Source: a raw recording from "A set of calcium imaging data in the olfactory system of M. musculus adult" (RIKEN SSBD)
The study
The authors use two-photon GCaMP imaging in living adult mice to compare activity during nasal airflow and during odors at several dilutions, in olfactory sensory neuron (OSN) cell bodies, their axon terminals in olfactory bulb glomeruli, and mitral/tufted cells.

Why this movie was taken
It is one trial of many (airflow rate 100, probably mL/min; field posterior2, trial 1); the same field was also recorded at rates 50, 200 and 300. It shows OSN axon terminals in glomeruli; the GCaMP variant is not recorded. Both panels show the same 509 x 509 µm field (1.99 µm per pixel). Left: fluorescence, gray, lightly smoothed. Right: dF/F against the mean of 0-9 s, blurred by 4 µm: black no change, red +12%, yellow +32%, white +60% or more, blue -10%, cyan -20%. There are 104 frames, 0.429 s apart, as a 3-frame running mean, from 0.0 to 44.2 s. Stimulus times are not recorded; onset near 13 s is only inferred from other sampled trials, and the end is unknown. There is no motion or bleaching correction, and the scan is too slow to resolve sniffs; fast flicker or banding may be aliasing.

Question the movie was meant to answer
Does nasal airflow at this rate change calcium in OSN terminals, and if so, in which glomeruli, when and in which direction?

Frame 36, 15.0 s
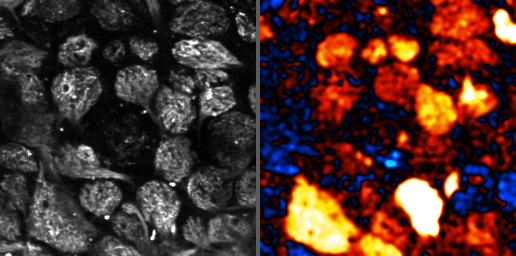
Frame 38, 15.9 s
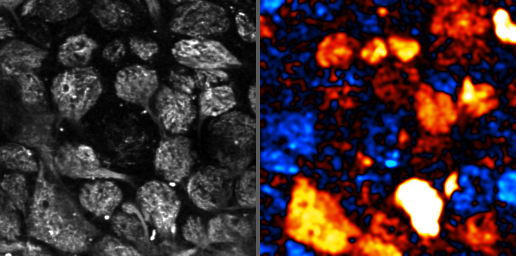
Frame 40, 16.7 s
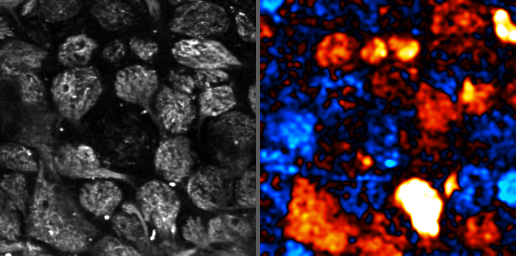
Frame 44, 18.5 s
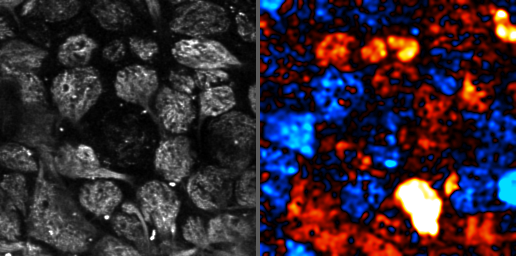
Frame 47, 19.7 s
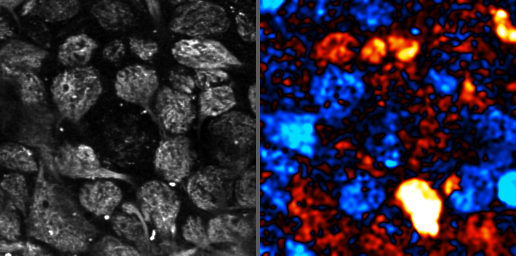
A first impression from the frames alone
Suppression comes in two timings: fast and deep, or delayed and shallow. Seen: the round edge glomerulus and hazy patch are clearly low by 15.9 s, about 2 s after the first rises. The bright round and cored glomeruli are near or above baseline then and fill in only around 18.5-20 s, reaching about -12% and -8%. Known: terminal calcium can fall through reduced OSN firing or through presynaptic GABA-B and D2 action. Inference: the fast group may be direct loss of OSN firing, and the slow group network inhibition that builds up. A shared slow blood-volume change could mimic the second group.

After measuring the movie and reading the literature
An early flash makes some dimming look late
When air flows through a mouse's nose, some clusters of smell-nerve endings dim at once and two others dim seconds later, but those two first brighten briefly, and adding that flash to the common dimming accounts for much of the delay, though not all of it in one cluster.

Mechanism could not be tested here: that needs receptor block, cell-body imaging or a calcium-insensitive channel. What can be tested is the time course, in one field of presumably one mouse, over six movies.

Airflow through the nose raises calcium in some olfactory sensory neuron terminals and lowers it in others. The first reader saw an early, deep group and a late, shallow group of lowered glomeruli. The traces are real. Edge, hazy and corner glomeruli reach half their fall by 15.9-16.7 s, bright round and cored at 19.3 and 18.4 s. The order of edge and corner before bright round and cored holds in six of six movies. Drift is at most 0.2 pixel, and the dark surrounds of the late glomeruli do not dip. The three-frame running mean is too short to produce a gap of 2-3 s.

The late pair brightens before it dims, in six of six movies, and far more than its dark surroundings. Adding a transient rise to the fast glomerulus's fall describes both better than a delayed fall with equally many parameters: 12 of 12 glomerulus-movie pairs, and 20 of 20 template pairs for each glomerulus. On the four-trial mean it explains 94% and 91% of variance, against 72% and 50%. Among image blocks without a rise, depth and timing are unrelated, and two timing clusters fit hardly better than one. The lower-right round glomerulus is shallow yet fast.

Several results go against a complete account. Bright round keeps a positive lag in six of six movies, beyond noise in five, although other templates shrink it to a median of 0.6 s. Cored shows such a lag only at rate 300. A top glomerulus is late with little rise. Across 13 glomeruli, depth predicts timing about as well as the early rise does. For the other nine suppressed glomeruli the sum wins only 36 of 54 times, often narrowly. Held-out prediction is modest, and the late dip varies between trials.

So an early rise probably hides much of the suppression in two glomeruli, about 60% likely as the main cause of their delay. A separate slow suppression remains possible, mainly in one, and excitation followed by undershoot is not excluded.

The record has no paper text, and the probable source, Iwata et al. 2017, was seen only in a reference list. The nearest paper opened, PMC7335155, describes inhibitory odor responses in these terminals; PMC8059884 describes biphasic glomerular input to odors. What is left is an airflow case of known response diversity.

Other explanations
1. Two suppressive processes, one slower (the first reader's idea). For: bright round residual lag in 6 of 6 movies, late top glomerulus, depth-timing relation across 13 ROIs, trial-varying late dip beside a stable lower-right dip of -9 to -13%. Against: cored has no positive lag in 5 of 6; fast-shallow glomeruli exist; two timing clusters fit little better than one (BIC 485 v 487). About 20%. Whether it would be GABA-B, D2 or firing loss is untested.
2. Excitation then adaptation or undershoot in the two late glomeruli, unrelated to the fast suppression. For: at rate 300 cored has a longer rise and later fall. Against: similar recovery times (block medians 27.9 v 26.6 s). About 15%; the sum fit cannot exclude it.
3. Blood volume, focus or motion. Against: drift <=0.2 px; dark surrounds at 18.5-24.5 s change +2.1% beside bright round and -0.7% beside cored; neighbours differ in sign. No calcium-insensitive channel. About 3%.
4. Stray light makes the early rise. Against: core rise 0.022 and 0.021 units v 0.0019 and 0.0003 in dark surrounds. Out-of-plane axons not excluded. About 2%.
Processing: the 3-frame running mean blurs over about 1.3 s and was applied to all ROIs alike, so it cannot by itself make a 2-3 s difference between glomeruli; it does hide sub-second order. Offset and display gamma change depths, and clipping was avoided by using the gray panel. Trial averaging did not create the order, which is seen in single movies.

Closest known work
Nearest: PMC7335155 (opened at passages): mouse OSN terminals and cell bodies; says inhibitory responses are more easily detected in glomeruli than in cell bodies. Same: decreases in OSN glomeruli. Differs: odors, not airflow, and no timing of decreases in the passages read. Left as new: airflow, and the rise-then-fall time course of two glomeruli.
PMC8059884 (opened at passages): glutamate input to mitral/tufted cells is purely suppressed in 7.2% and biphasic in 3.5% of glomerulus-odor pairs. Same: biphasic beside purely suppressed glomeruli. Differs: odor, glutamate sensor.
PMC8578712 (opened at passages): a GABA-B blocker leaves mitral/tufted suppression in place. Postsynaptic cells, so indirect.
PMC9925048 (opened at passages): locust receptor neurons show excitatory, delayed, offset and inhibitory motifs. Same: varied time courses, inhibition with OFF rise. Differs: insect, odor; 'delayed' there is slow excitation.
PMC12506969 (opened at passages): airflow discrimination in mice; no OSN-terminal suppression timing in the passages.
PMC6596515 (Wu et al. 2017, airflow maps): not in the open collection, not read.

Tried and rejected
Delayed copy of the fast fall as sole account: worse than the sum in 12 of 12 pairs for bright round and cored; not rejected elsewhere (36 of 54 for the other 9 ROIs). Two-cluster timing split: BIC gain of only 2. Stray light and drift as main causes: rejected. My first statement that amplitude does not matter was too broad: it holds for blocks without a rise, but across 13 ROIs depth and timing are related. Zero residual lag for both late glomeruli: rejected for bright round with the edge and big lower-left templates. ROIs were drawn by hand, and the block threshold omits dips under 6%.

